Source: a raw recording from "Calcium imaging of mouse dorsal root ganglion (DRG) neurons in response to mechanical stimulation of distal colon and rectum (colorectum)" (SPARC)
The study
The authors remove mouse colorectum with its spinal nerves and dorsal root ganglia (DRG), keep them in 32–34°C Krebs solution, stimulate the colorectum mechanically and then chemically, and image neurons in the attached ganglia to map which respond and where they lie.

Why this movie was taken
It is one of many recordings, across mice and ganglia from T12 to S1, made to characterise colorectal sensory neurons; it was not picked for what it shows. Here: L6 ganglion, female, 21.7 weeks, zymosan group. The file name suggests graded distension (steps from 15 to 60 mmHg); onset times are not recorded. VGLUT2 sensory neurons express GCaMP6f (brighter when calcium rises); few of a ganglion's neurons serve the colon. Top: widefield fluorescence, reduced in size. Bottom: same field, aligned, each spot's rise over baseline relative to its surroundings (black none, white 4%), lightly smoothed; whole-field changes are hidden, and movement, focus shifts or debris can light it up. 175 frames, 0 to 34.8 s, one kept in 12, so brief events can be missed. Scale not recorded.

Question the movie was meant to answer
Do any neurons in this ganglion change their calcium signal during the recording, and if so which, when and for how long?

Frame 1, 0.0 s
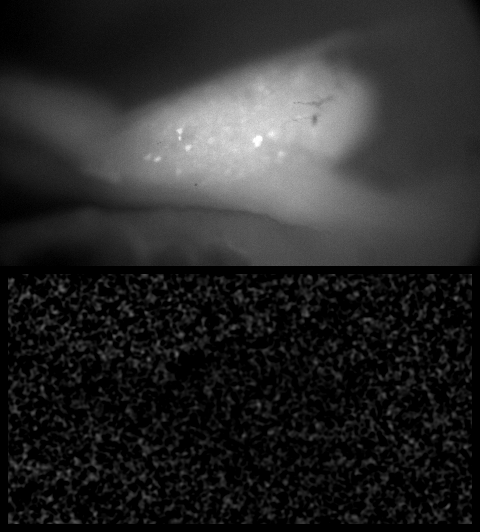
The L6 dorsal root ganglion houses the cell bodies of sensory neurons whose peripheral axons run to pelvic targets, including the colorectum, and whose central axons enter the spinal cord. In colorectal afferents generally, stretch of the gut wall opens mechanosensitive channels at the endings, and spikes travel to the ganglion. There they invade the soma and open voltage-gated calcium channels. GCaMP6f then brightens within tens to hundreds of milliseconds and fades as calcium is pumped out or buffered, so a responding neuron should appear as a soma-sized spot, lasting longer if firing is sustained. Graded distension would probe each neuron's threshold and whether it adapts, and zymosan, an inflammatory agent, may have sensitised these afferents.

At the start, no neuron stands out as active: the rise-over-baseline map holds only fine, faint speckle, with no soma-sized spot over the ganglion. The ganglion itself is a tapering swelling continuous with nerve or root tissue, packed with dim, rounded somata. A handful are much brighter, but that static brightness could reflect strong GCaMP6f expression, high resting calcium or injured cells, so it does not by itself show firing. Most neurons here probably serve targets other than colon, so few responders are expected.

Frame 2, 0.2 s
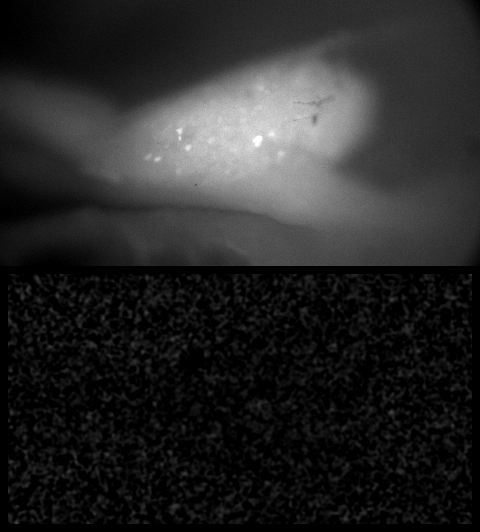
The ganglion's neurons stay at rest over this fifth of a second, with no soma showing a calcium rise that can be told apart from noise. The speckle has reshuffled and dimmed across tissue and empty background alike, so it does not come from cells. The brightest soma, in the middle of the ganglion, now coincides with a very faint, ring-like patch, but this is no stronger than the surrounding flicker. In so bright a cell, a tiny shift or change of focus could produce it, so I would not call it a response unless it grows and fills the soma.

The other bright somata hold their intensity, which fits a stable difference in expression or resting calcium better than a burst caught midway. Colorectal afferents here are probably either unstimulated or still below threshold, though the interval is too short to separate these.

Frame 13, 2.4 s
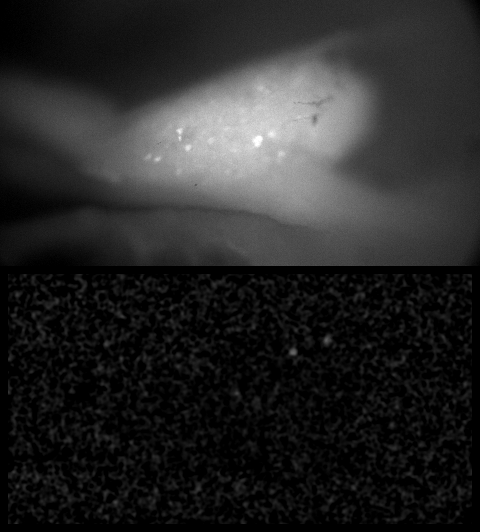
Two neurons in the broad end of the ganglion appear to have begun firing, the first candidate responses of the recording. The first shows a calcium rise by 2.0 s as a compact, soma-sized spot, and it is still raised at 2.4 s. A second, fainter one has joined it nearby, closer to the ganglion's edge. Both rises are small, roughly 1–2% over baseline, which fits one or a few spikes, perhaps diluted by out-of-focus light from overlying tissue.

Neither spot coincides with a conspicuously bright soma, so resting brightness is not marking the active cells here. The ring over the brightest soma did not grow, which supports reading it as noise or movement. Dark branching marks lie near the new spots, but a shift of tissue should also light their edges, and it does not.

Their staggered onset could reflect different thresholds to rising colorectal pressure, or spontaneous firing; without a stimulus time I cannot tell. Persistence or repetition would strengthen the case, especially for the second cell.

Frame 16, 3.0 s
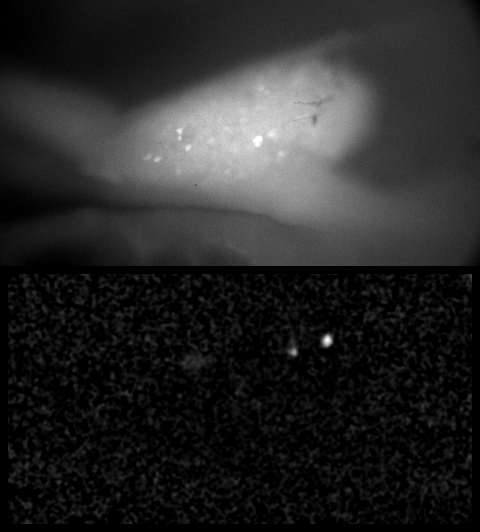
The second neuron, near the ganglion's edge, is now firing convincingly: its calcium rise climbs through every frame from 2.4 to 3.0 s and approaches the 4% top of the map at its centre. GCaMP6f reports a single spike within about a tenth of a second and then decays, so a climb lasting 0.6 s probably means repeated spikes whose calcium adds up faster than it is cleared. My earlier "one or a few spikes" no longer fits this cell.

The first neuron behaves differently, sagging at 2.6–2.8 s and recovering by 3.0 s, as expected if its firing paused and resumed. A faint extension now beside it could be a neighbouring soma or its own process. Such independent time courses argue against tissue movement.

A broad, very faint patch persists from 2.6 s near the opposite, tapering end, possibly a deeper, blurred neuron, but it remains unproven. Distension could drive both cells, but spontaneous firing is not excluded.

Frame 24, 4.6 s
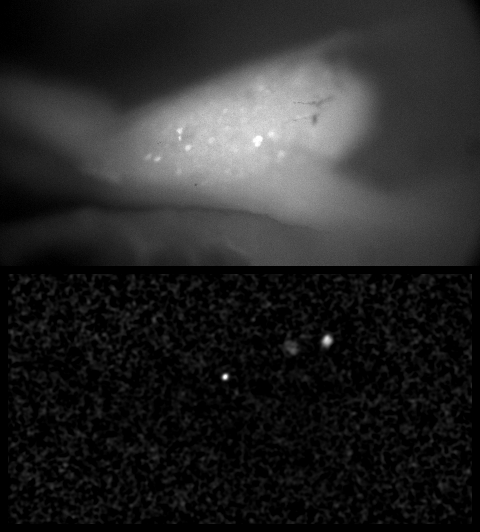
A third neuron has started firing in mid-ganglion: its soma is faint at 4.0 s and strongly raised by 4.4–4.6 s. Its rise is compact and stays put, which argues against drifting debris. It looks smaller than the second cell, perhaps a small-diameter neuron or just one in sharper focus.

The first neuron resumed firing as a stronger burst, bright from 3.2 to 3.8 s, then lost most of its signal by 4.4 s. Calcium clearance and GCaMP6f decay can explain a fall that fast once spiking slows or stops. A broader, faint round patch remains around its position, so a larger or deeper neighbouring soma is probably active too, more likely than a process.

The second neuron holds near the top of the map and only begins to dim at 4.6 s, implying sustained spiking. The diffuse patch toward the tapering end faded by 4.4 s, as a deep neuron's transient might. Sequential recruitment would fit rising distension, but independent spontaneous firing remains possible.

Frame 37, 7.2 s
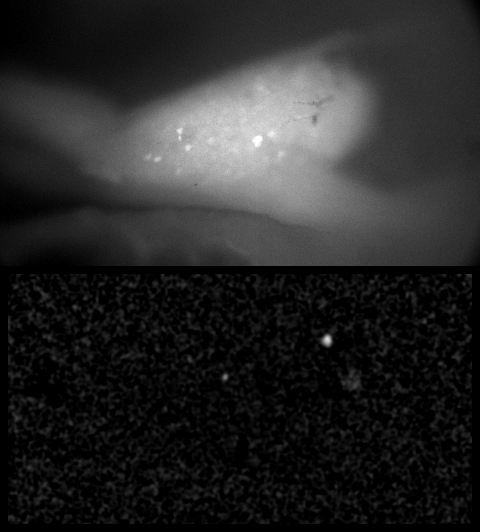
The third neuron, in mid-ganglion, has probably slowed its firing sharply. Its calcium peaks near 5.6 s, stays strongly raised through 6.4 s and falls to about a third of that peak by 7.2 s. A plateau of about 2 s needs repeated spikes, since calcium from a single one would have been largely cleared, and a fall spread over a second or so suggests spikes thinning out as extrusion takes over. The second neuron fires on. Its dip around 4.6–5.0 s was not the start of a decline as I suggested, because it brightens again by 6.0–6.4 s, so its spike rate probably fluctuates.

The first neuron probably adds a short, weaker burst at 6.2–6.4 s, as a compact rise within the fading broad patch beside it; both are lost by 7.2 s. The tapering-end patch also returns faintly around 5.4–6.2 s. Another faint, broad patch builds from about 5.4 s near the rounded end, where tissue is out of focus. This may be a deeper neuron, but it is weak.

One cell slowing while another continues could reflect rapid versus slow adaptation to distension, or simply independent spontaneous bursts.

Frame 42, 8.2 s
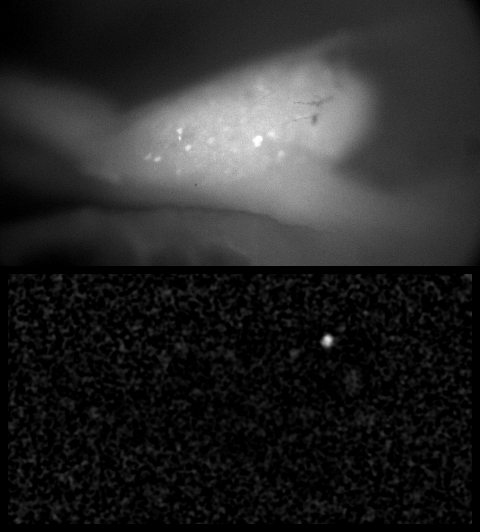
The third neuron has now returned to rest: its soma is faint at 7.4 s and indistinguishable from noise by 7.6 s. Its residual calcium has been pumped out or buffered, with no new spikes to replace it. The whole episode lasted about 3.5 s, and the return to baseline favours a real, finished burst over a lasting shift of focus.

The second neuron is the only clearly active cell left, and its soma stays near the top of the map in every frame. It has been raised for nearly 6 s, far longer than GCaMP6f decay alone could explain, so it is probably still spiking. Slowly adapting stretch-sensitive afferents behave this way under maintained distension, but ongoing spontaneous firing would look the same.

The broad patch near the rounded end persists weakly to 8.2 s and stays in place. That modestly supports a deep, blurred neuron with a small sustained rise, though slow local defocus is not excluded.

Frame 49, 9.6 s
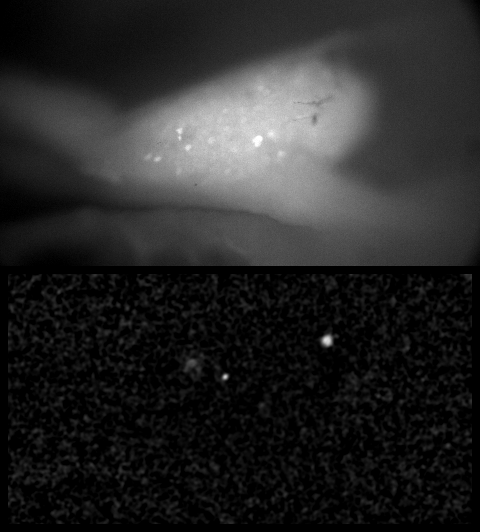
The third neuron has probably started a second burst. A compact rise is present at its mid-ganglion site by 9.2 s and stronger at 9.4–9.6 s, after about 1.5 s at rest. Firing again so soon means the cell had not simply fallen silent, which weakens my suggestion of plain rapid adaptation. A new pressure step, a contraction of the gut wall or intrinsic bursting could each restart it.

A broad, faint patch toward the tapering end appears alongside it and builds to 9.6 s, roughly where one faded by 4.4 s. Recurrence makes a deep, blurred neuron more likely. Their near-simultaneous onset could mean a shared stimulus, but one coincidence proves little.

The first neuron's site shows a weaker, compact rise at 8.4–8.8 s, gone by 9.2 s, consistent with a few spikes. The second neuron stays strongly raised, now for about 7 s, while the patch near the rounded end weakens, leaving that candidate unproven.

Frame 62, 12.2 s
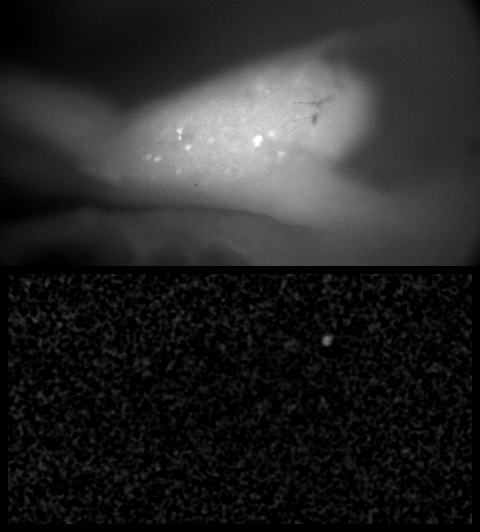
The second neuron, near the ganglion's edge, is probably slowing its firing after more than 9 s of raised calcium. Its soma stays strongly raised through 11.4 s, weakens at 11.8 s and is roughly half as bright by 12.2 s. Clearance now seems to outpace calcium entry through spike-opened channels, as expected if spikes are becoming sparse or have stopped. This cell has dipped and recovered before, so I would not yet call the episode over.

The third neuron's second burst was brief: its rise is down to about half by 10.0 s and lost in noise by 10.8 s, roughly 1.5 s against 3.5 s for the first, so it probably fired fewer spikes. The broad patch toward the tapering end outlasts it, fading gradually until about 12.0 s. That separate, slower decay argues against light scattered from the third neuron and fits a deeper or larger soma.

Activity is winding down across the ganglion, perhaps from falling pressure or adaptation, though independent bursts ending by chance remain possible.

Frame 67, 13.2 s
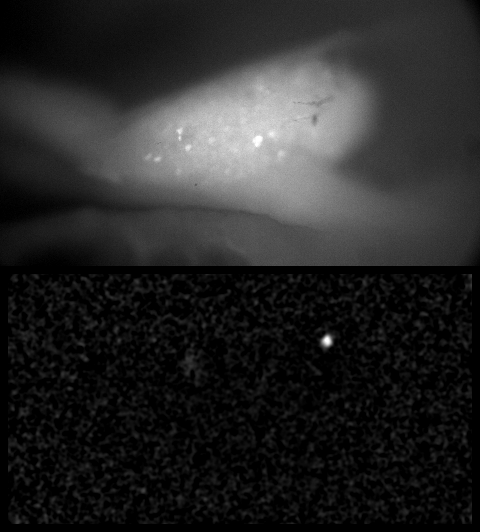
The second neuron has resumed strong firing. Its calcium sinks a little further until about 12.6 s, then climbs through every frame from 12.8 s to near the top of the map at 13.2 s. The soma never reached baseline, so spikes probably became sparse and then quickened again, with new calcium entry adding to what had not yet been cleared. My reading that activity was winding down across the ganglion was premature.

The deep, blurred candidate toward the tapering end also returns: a broad, faint patch appears where earlier ones faded, from 12.4 s, slightly before the second neuron's upturn, and persists to 13.2 s. Repeated appearance at one site strengthens the case for a real neuron, though its spread could include several out-of-focus somata or local defocus.

The third neuron stays at rest, so whatever restarted firing did not recruit every earlier responder. A pressure step or gut contraction exciting afferents with different thresholds or receptive fields would fit, as would independent bursting.

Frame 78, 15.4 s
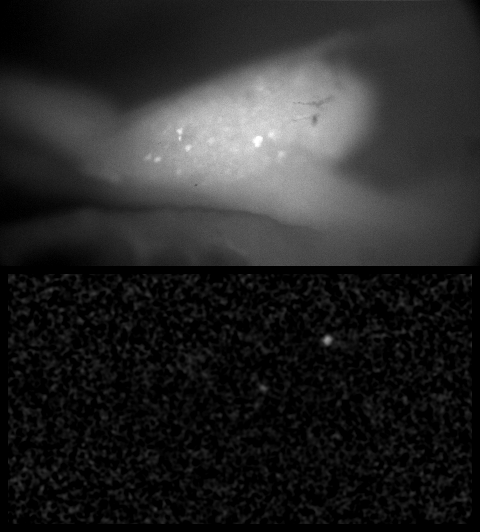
A fourth neuron has started firing in mid-ganglion. Its compact, weak rise is barely detectable at 14.6 s, clearer by 15.0 s and still present at 15.4 s. It lies about five soma diameters from the third neuron, which stays at rest, so this is a different cell recruited late, probably with a few spikes so far. It starts as the second neuron declines, which argues against one common drive setting both cells' firing.

The second neuron is probably slowing again. Its renewed burst keeps the soma near the top of the map until about 14.4–14.6 s, then calcium falls to roughly half by 15.4 s, its second such sag in about 3 s.

The whole ganglion also shifts at about 15.0 s, in one step, by far less than a soma's width. Traction from a change in colorectal pressure could do that, and a late-recruited neuron would then be a candidate higher-threshold afferent, though independent firing remains possible.

The deep candidate toward the tapering end fades by about 14.2 s, roughly 2 s after it appeared, and a faint rise begins there again by 15.4 s.

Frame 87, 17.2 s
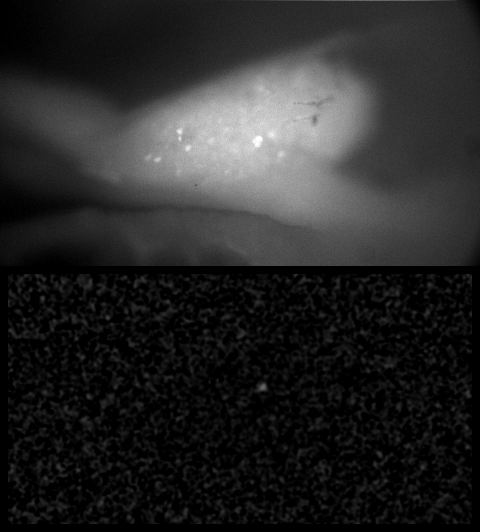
The second neuron has stopped firing, or nearly so, and its calcium has returned to baseline for the first time since about 2.4 s. A brief burst comes first, as its soma brightens again at 16.0 s. The signal then falls steadily through 16.8 s and is close to noise by 17.2 s. Roughly a second is enough for calcium clearance and GCaMP6f decay once spikes cease. The ganglion stays displaced after its step at 15.0 s, so if that marks raised pressure, this halt fits adaptation or the end of a spontaneous episode better than falling pressure.

The fourth neuron stays raised throughout and is slightly stronger at 17.2 s. Having lasted over 2 s, its episode probably involves repeated spikes rather than the few I suggested. Its persistence makes a shared off-signal or loss of focus unlikely to explain the second cell's silence. The third neuron rises weakly and briefly at 16.2–16.4 s, consistent with one or a few spikes.

The hint of the deep candidate toward the tapering end was real: a broad patch is clearest around 15.8–16.0 s and fades by about 17.2 s. It overlaps the second neuron's burst, weakly suggesting shared drive.

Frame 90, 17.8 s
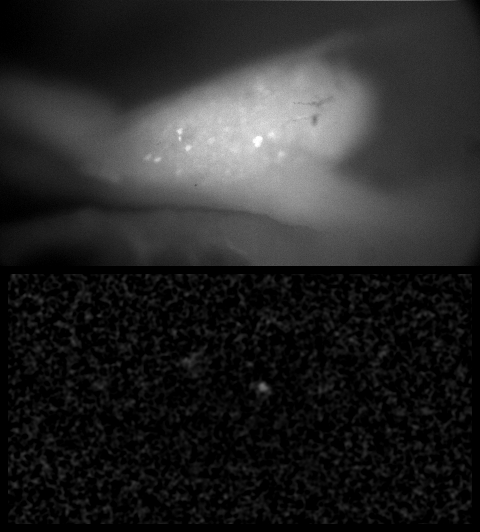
The fourth neuron is still firing and has probably quickened slightly: its mid-ganglion soma stays raised in every frame and is a little brighter and fuller by 17.6–17.8 s. This episode has now lasted about 3 s, so fresh calcium entry must still be matching or exceeding clearance. The second neuron remains at baseline, which supports a real halt in its firing rather than another brief sag.

The deep candidate toward the tapering end has probably become active again. Its site is barely distinguishable from noise through 17.4 s, then a broad, faint patch appears at 17.6 s and holds its place at 17.8 s. This comes while the second neuron is silent, which weakens the shared drive between those two that I suggested from their last overlap. A blurred soma or several cells could give this diffuse rise. The ganglion makes no step movement at this moment, so a tissue shift is a poor explanation, though very local defocus is not excluded.

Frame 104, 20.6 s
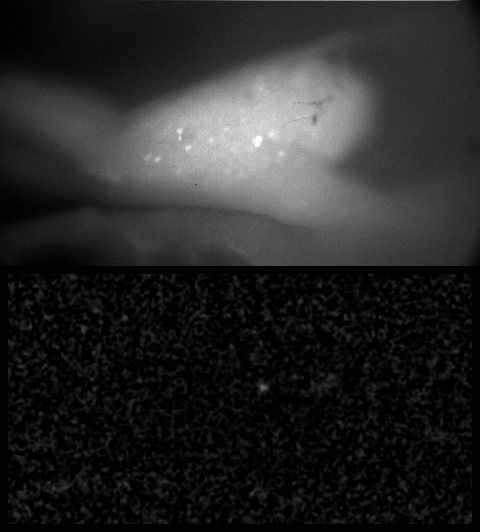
The fourth neuron keeps firing, and its episode is now about 6 s old. Its mid-ganglion soma dips slightly by 18.4 s, brightens to a peak around 19.6 s, then weakens to about two-thirds of that by 20.4 s without reaching baseline. Spiking probably quickened and then thinned, with calcium clearance now outpacing entry. The ganglion steps part of the way back toward its earlier position at about 19.9 s, just as this cell weakens; a release of colorectal pressure could explain both, but nothing here records it. The second neuron stays essentially silent, so its halt has lasted over 3 s.

The deep candidate toward the tapering end is lost in noise by 18.2 s, so that episode lasted under a second.

A broad, faint rise develops instead beside the dark marks, toward the rounded end, from about 17.6 s, and is still present at 20.6 s. It may be one or more deep neurons, at a site distinct from the earlier rounded-end patch. It does not follow the ganglion's step at 19.9 s, so movement of the marks is less likely to cause it. Different receptive fields or thresholds, or independent bursting, would fit these unmatched time courses.

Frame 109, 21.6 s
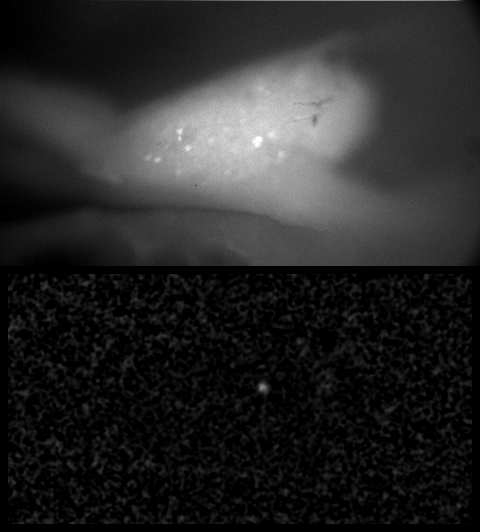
The fourth neuron has quickened its firing again without first coming to rest. Its mid-ganglion soma is weakest around 20.4–21.0 s, brightens from 21.2 s and is clearly stronger and fuller by 21.6 s. The fall at 20.6 s was therefore a lull rather than the end of this episode, now about 7 s old. A recovery over roughly half a second fits several new spikes adding calcium to what had not yet been cleared.

The ganglion makes a second, larger step in the same direction as the one at 15.0 s, at about 21.3 s, as this cell recovers. Two steps about 6 s apart would fit successive pressure steps, with this neuron excited by both and the second neuron still silent, though the pressure itself is not recorded.

The broad rise beside the dark marks, toward the rounded end, persists at nearly constant strength. Lasting about 4 s in one place and unchanged by the tissue step, it is more likely a deep neuron's modest, sustained firing than movement. The deep candidate toward the tapering end shows no activity.

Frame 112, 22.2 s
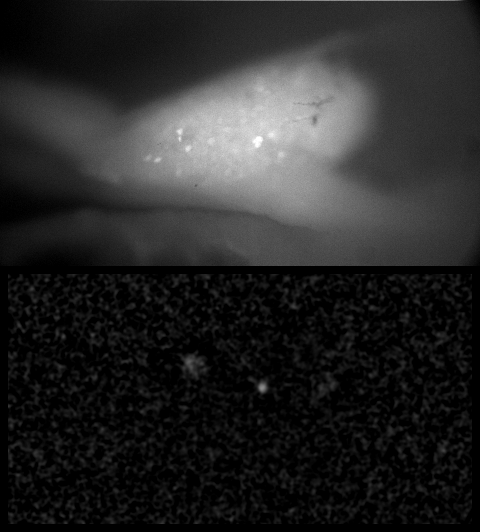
The deep candidate toward the tapering end has probably begun another burst. Its site is barely above noise at 21.8 s, plainly raised by 22.0 s and stronger at 22.2 s. A rise over roughly 0.4 s fits several spikes whose calcium adds up faster than it is cleared. The signal is broad but now rounded, with a brighter core, as expected of a soma blurred by overlying tissue. The ganglion's step was complete by about 21.4 s, before this rise began, which also makes a neuron, or a tight cluster of them, more likely than tissue movement.

The fourth neuron fires on, its soma slightly above the strong level it regained by 21.6 s, while the second stays silent. Both the deep candidate and the fourth neuron strengthen within about a second of the step, which would fit a shared pressure stimulus, although their earlier episodes did not match closely and chance overlap is possible. The weak rise beside the dark marks persists.

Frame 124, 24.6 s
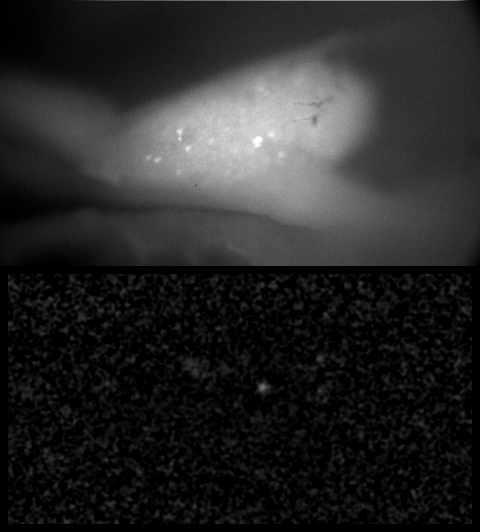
A compact soma near the ganglion's edge in the broad end, the second neuron by position, has fired again after almost 6 s of silence. Its calcium is up by 23.0 s, sags, rises a little again at 23.8 s and is nearly lost by 24.6 s. This weaker, two-humped rise fits short groups of spikes, unlike its earlier sustained discharge, so its halt was a pause. A faint, brief spot at 24.6 s, slightly deeper, lies well away from the first neuron, which stays at rest; it may be another weakly active cell but is near noise.

The deep candidate toward the tapering end peaks about 22.4 s, then declines slowly, remaining faint at 24.6 s. At nearly 3 s this is one of its longest episodes. A weaker patch appears beside it by 23.2 s, on the mid-ganglion side, and is clearest around 23.8 s; its later timing suggests another blurred neuron, though shared scattered light is possible.

The fourth neuron fires throughout, now about 10 s into its episode. Overlapping activity could reflect shared gut input, but the staggered onsets still allow independent bursting.

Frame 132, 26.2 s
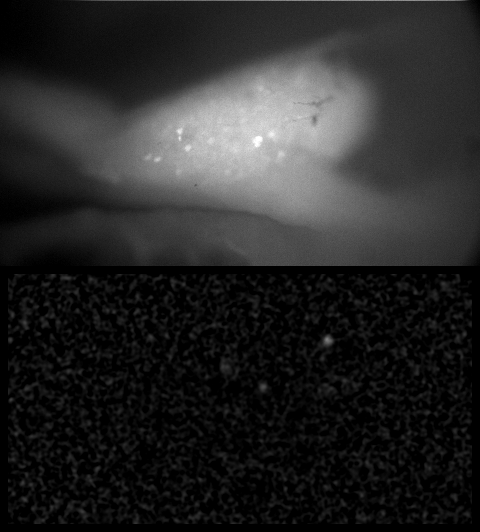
The second neuron, near the ganglion's edge, has fired again, about 2 s after its last short burst. Its soma is barely above noise at 26.0 s and clearly raised by 26.2 s, a jump fast enough for a brief cluster of spikes. The ganglion springs back from its displaced position at about 26.1 s, so if that marks the release of pressure, this cell fires as pressure falls rather than while it is held. The first neuron stays at rest; the faint, intermittent spot at 24.6 and 25.6 s lies at a different site, between it and the rounded end.

The fourth neuron is slowing: its signal weakens gradually from 24.8 s but stays above baseline at 26.2 s. A gradual fade suggests spikes becoming sparse rather than stopping.

The deep candidate toward the tapering end holds until 24.8 s and is lost by about 25.4 s. A faint patch on its mid-ganglion side then appears by 25.6–26.2 s, without it. That favours the second blurred neuron I suggested over light scattered from the first candidate. One cell rising as others fall fits different receptive fields or independent bursting better than one common excitatory drive.

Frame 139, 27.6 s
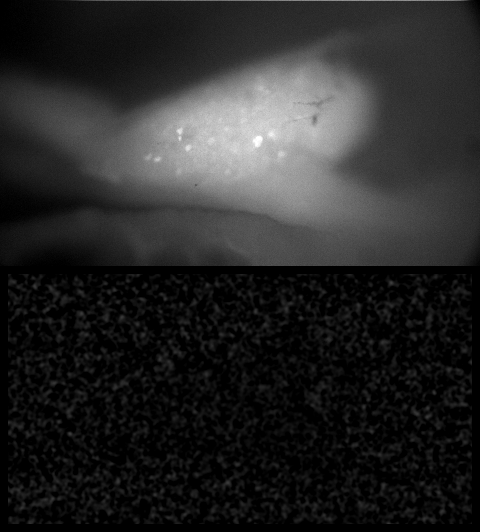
The second neuron has fired one more burst and stopped, leaving no cell clearly active for the first time since firing began near 2 s. Its calcium climbs from 26.2 s to near the top of the map at 26.6 s, stays strong at 26.8 s, then falls close to noise by 27.6 s. That roughly one-second fall fits a tight group of spikes followed by unopposed clearance. This burst is stronger than the one at 23.0 s, so the cell was not simply running down.

The fourth neuron drops to about a quarter of its peak by 27.0 s and lingers barely above noise, ending a main episode of about 12 s. Its spiking was therefore winding down almost to a stop, not merely becoming sparse as I suggested. The blurred candidate on the mid-ganglion side is gone by 26.8 s.

The fourth neuron falls soon after the ganglion's return at 26.1 s, as it might if colorectal pressure had just been released. The second neuron, however, peaked after that return, so it did not simply follow the same drive, and earlier pauses caution against calling this final.

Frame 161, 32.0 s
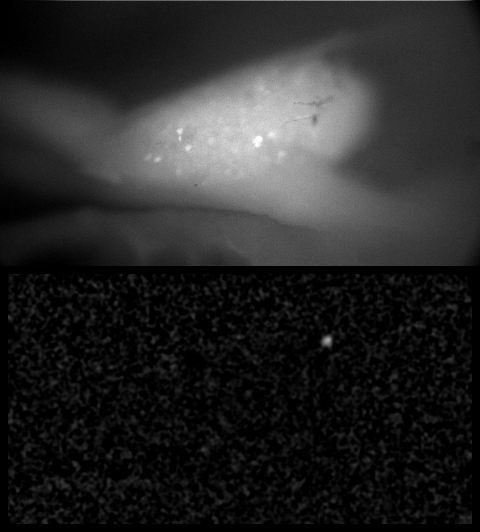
The second neuron, near the ganglion's edge in the broad end, has started firing again after roughly 3.5 s of rest. Its compact soma is barely above noise at 31.2 s, clearly raised by 31.4 s and still climbing at 32.0 s, to an estimated 2–3% over baseline. This probably reflects a cluster of spikes, and it shows that the shutdown near 27.6 s was another pause, as I cautioned.

Before that, a weaker, broader round rise appears in the rounded end, beyond the dark marks, building from about 29 s, peaking at 30.0 s and gone by about 30.8 s. Its site is separate from the first neuron and from the earlier blurred patches, so it is probably another out-of-focus soma firing a short group of spikes. The ganglion does not shift then, which argues against movement.

The third neuron and the candidates toward the tapering end stay at rest, and the fourth neuron fades out by about 30 s. The second neuron restarting without them, and with no new shift of the ganglion, fits intermittent intrinsic firing or input confined to its own receptive field.

